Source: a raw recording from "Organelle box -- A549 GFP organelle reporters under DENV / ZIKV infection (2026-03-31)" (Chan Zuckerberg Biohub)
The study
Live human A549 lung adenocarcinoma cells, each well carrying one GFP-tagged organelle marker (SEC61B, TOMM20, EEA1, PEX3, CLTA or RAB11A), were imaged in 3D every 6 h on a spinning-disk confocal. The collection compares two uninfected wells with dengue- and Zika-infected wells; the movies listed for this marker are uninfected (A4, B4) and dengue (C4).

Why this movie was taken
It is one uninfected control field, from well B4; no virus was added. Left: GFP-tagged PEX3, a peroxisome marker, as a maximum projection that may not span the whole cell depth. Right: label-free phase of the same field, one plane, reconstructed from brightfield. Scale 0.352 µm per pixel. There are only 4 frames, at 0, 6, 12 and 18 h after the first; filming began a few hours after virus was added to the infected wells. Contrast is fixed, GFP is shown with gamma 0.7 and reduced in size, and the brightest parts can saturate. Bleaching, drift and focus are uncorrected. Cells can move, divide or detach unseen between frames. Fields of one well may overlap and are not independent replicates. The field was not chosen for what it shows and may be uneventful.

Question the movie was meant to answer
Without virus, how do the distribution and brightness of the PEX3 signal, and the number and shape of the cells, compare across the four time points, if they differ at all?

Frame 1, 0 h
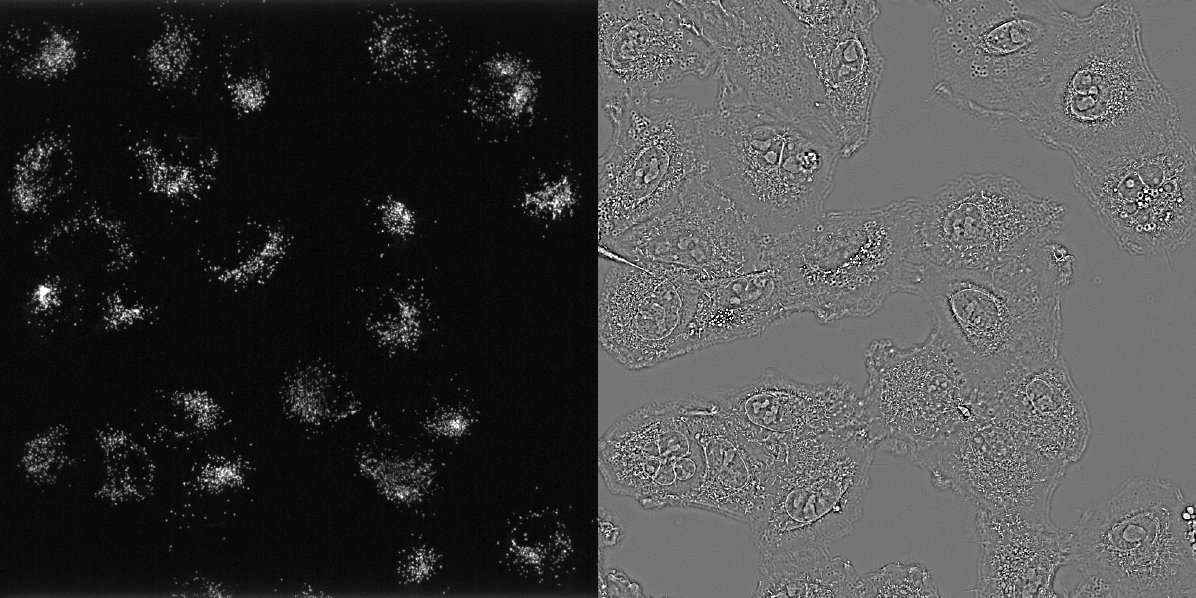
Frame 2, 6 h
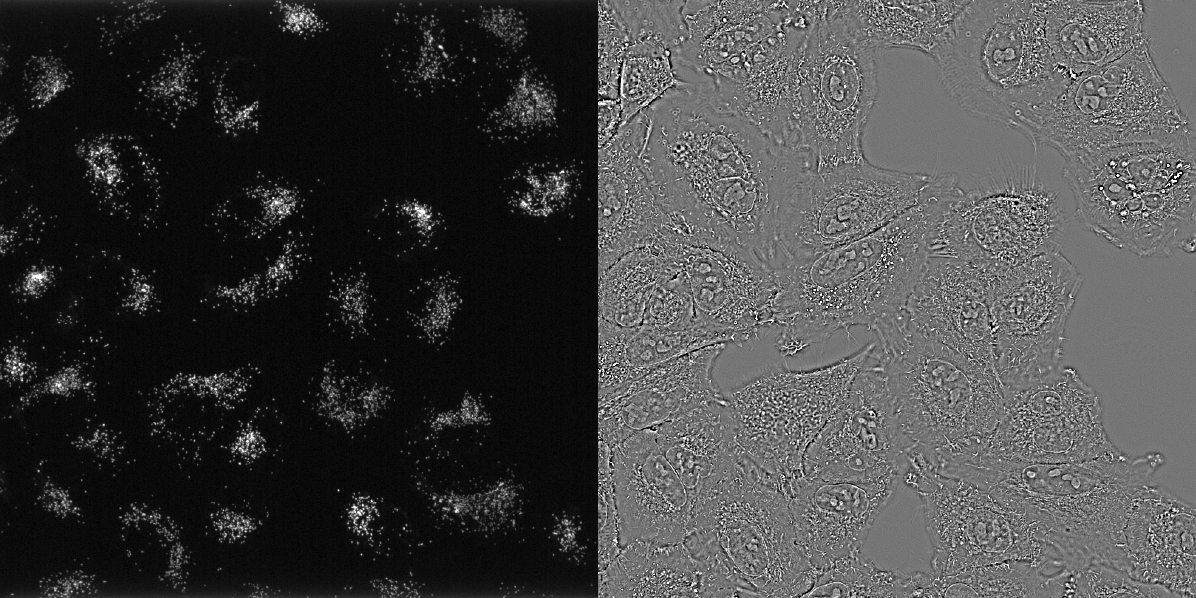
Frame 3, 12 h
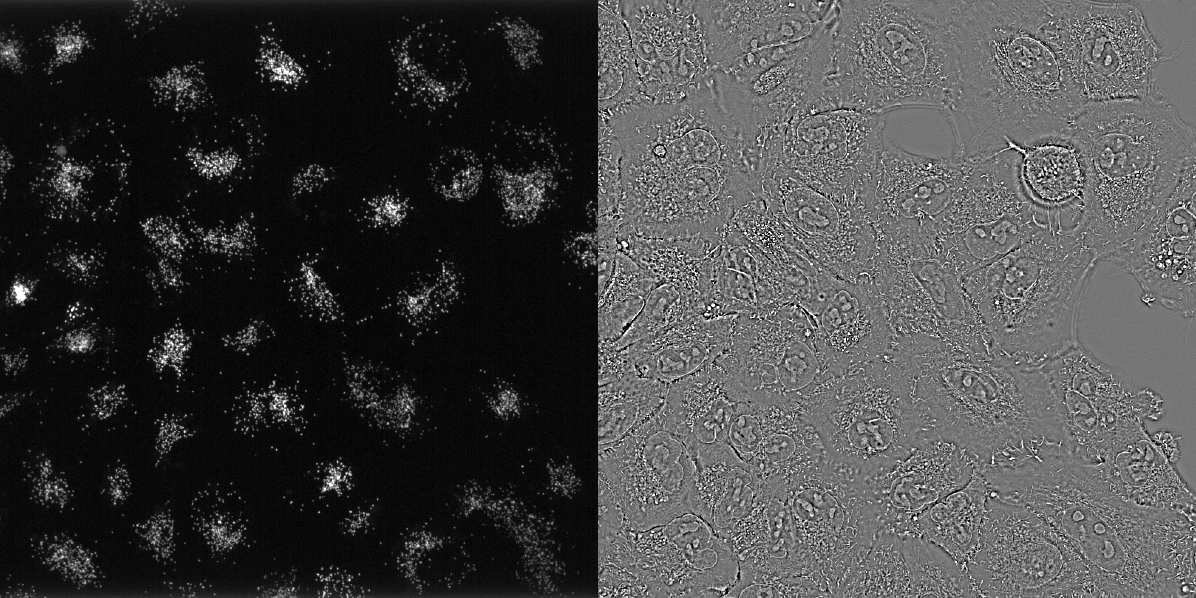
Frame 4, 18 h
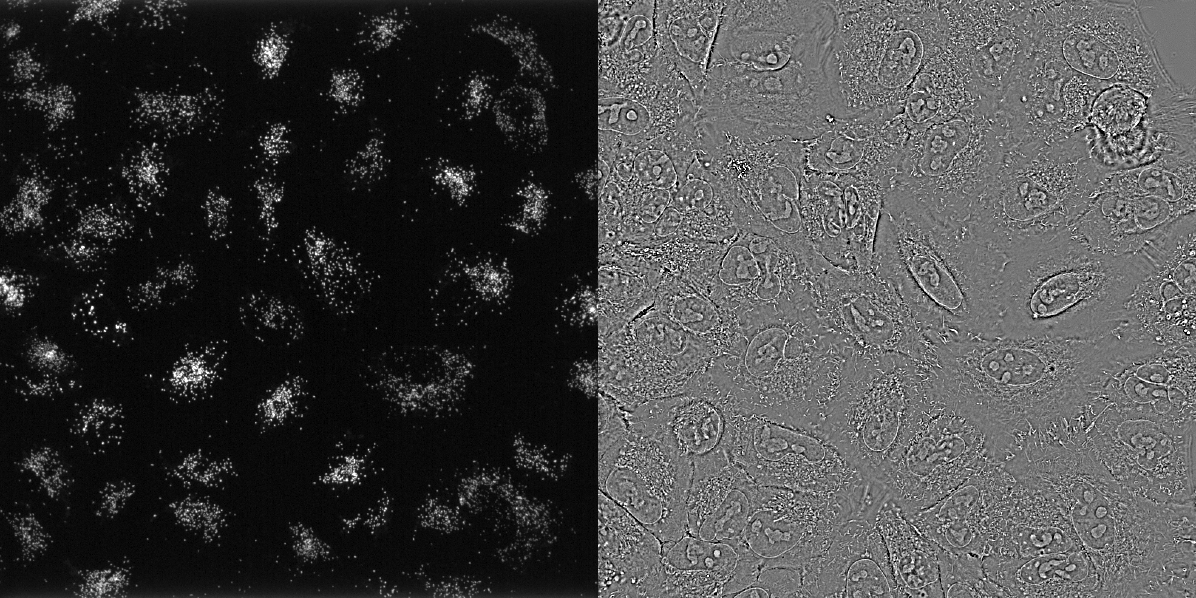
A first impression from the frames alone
Possible strongly unequal peroxisome inheritance at a division. Seen: at 0 h one large-nucleated cell holds a tight patch. At 6 h two abutting cells with smaller nuclei lie there, one with the patch and the other with only about ten dim puncta. Known: mammalian cells usually share peroxisomes about equally through gathering at the spindle poles, though unequal division occurs in some cell types. Inference: a patch tightly bound to one centrosome or otherwise clumped could pass whole to one daughter. No mitosis was captured, and a peroxisome-poor neighbour could have moved in.

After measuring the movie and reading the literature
Possible daughter cell left nearly without peroxisomes
In one uninfected field of human lung cancer cells, one cell with very few peroxisomes lies beside a peroxisome-rich one after a possible but unfilmed division, and a cell taken to be the same one has about nine times more peroxisome signal 12 hours later, in few but bright dots.

The division was not filmed, and the tests that would prove it (dense filming, full-depth stacks, lineage tracking) cannot be run on these four projected frames. What follows is one pair of cells.

The pair is really there. At 0 h a cell has a tight PEX3 patch; at 6 h two abutting cells with smaller nuclei lie in its place, one with the patch (190 units) and one with about 12 dots (12.8 units); the earlier cell had 243. The poor cell is near the 2nd percentile of 147 signal blobs in four uninfected fields, though three blobs are lower and a few others in this field are close; those were not inspected.

A cell taken to be the same one, still close to the patch-bearing neighbour, has 49.8 units at 12 h and 115 at 18 h. Its isolated dots go from 0.57 to 2.25 and 2.10, while all other isolated dots stay at 1.0, so no field-wide change of exposure or bleaching caused the rise. The later dots are about twice the median but at the 78th to 80th percentile, or the 59th by a less isolated measure: bright, not abnormal. Only 4 and 5 dots were measurable at 6 and 12 h.

Could division be that unequal? Of 7 uninfected dividing cells with a visible plate or furrow, 5 had under 30% of the intensity on one side, but only 2 stayed under 30% when the hand-drawn line was jittered, and none was as low as 6% (lowest 8.7%). In 3 of the 7, spot counts were nearly equal. Rounded cells show crescents or rings, not a tight patch, which speaks against the proposed clump passing whole. So uneven sharing is plausible here, and the extreme seen in the pair is not demonstrated.

The projection matters. It may miss part of the cell depth: dim dots at 6 h could mean that this cell's peroxisomes were out of range, and tilted spindles could make dividing cells look one-sided. Migration of an unrelated cell into the spot is the other main rival. The patch-bearing cell keeping 78% of the earlier signal fits unequal inheritance, but equally fits a cell that never divided. No second clear pair was seen by eye in five other movies.

The record has no paper. The nearest opened paper, PMC12033372, already reports asymmetric total peroxisome content in a subset of mouse mammary epithelial divisions; PMC2633614 reports ordered, equal sharing at spindle poles in other human lines. What might be new is a near-empty A549 daughter followed by recovery through few, brighter peroxisomes. At n = 1 this is a lead for dense 3D filming, and no cause was tested.

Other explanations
1. P is an unrelated low-peroxisome cell that moved in, with L being undivided A or P a daughter of another cell such as C (0 h, total 90, not re-identified with certainty at 6 h): about 25%. For: heavy migration, several newcomers at 6 h, other low-signal blobs in the same field. Against: straight shared border and smaller nuclei.
2. P's peroxisomes lay partly outside the projected depth or focus at 6 h: about 20%. For: P's dots are dimmer than usual then (0.57 against 0.99), and phase shows granular texture over its nucleus. Against: neighbours look in focus, and P still has few puncta at 12 and 18 h. Not excluded.
3. The 12 and 18 h cell is not P: about 10%, affecting only the recovery. Against: by eye it is the only cell nearby with sparse large puncta and stays close to L.
4. PEX3-tag expression variation or peroxisome loss: possible within any of these, no marker.
A field-wide exposure, bleaching or display change is excluded for the rise, since other puncta stay constant.

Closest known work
Nearest: PMC12033372 (passages opened): total peroxisomal content was asymmetrically apportioned in a subset of luminal and basal mouse mammary epithelial cell divisions (their Supplementary Fig. 2d, caption not seen). Same: unequal total peroxisomes between daughters. Differs: primary mouse cells, filmed or paired divisions, organelle age. Left as possibly new: one A549 cell near 6% of a pair's signal and its later rise; this is not in the passages read.
PMC2633614 (passages opened): in HEK293 and HeLa, peroxisomes cluster at both spindle poles, said to ensure equal numbers; it contrasts this with the commonly held view of stochastic partitioning.
PMC4172262 (passages opened): ER-targeted PEX3 is continuously imported into pre-existing peroxisomes, a possible route for puncta to brighten; not about inheritance.
PMC4046565 (abstract only): organelle-number fluctuations. PMC12706016 (abstract only): unequal mitochondria in chick neural progenitors.

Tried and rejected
Phase correlation for drift gave implausible shifts, so drift is unknown. A scan for sparse bright puncta was swamped by ordinary crowded cells, so it is not a valid negative. Half-splits of 11 rounded cells at the most uneven angle exaggerate asymmetry and some circles included neighbours; replaced by splits of the 7 with a visible plate or furrow. Plates, furrows and outlines were drawn by hand with the GFP in view, not blinded. Minor-side intensity and spot counts: 9% (45 vs 18 spots; the minor side has only 38% of the area), 35% (25 vs 28), 40% (53 vs 58), 28% (47 vs 28), 20% (52 vs 28), and in cytokinesis 22% (24 vs 16), 29% (32 vs 33). Spot counts merge in dense regions. Daughters of the main-movie mitotic cell at 12 h could not be identified at 18 h. Dengue movies were not measured.

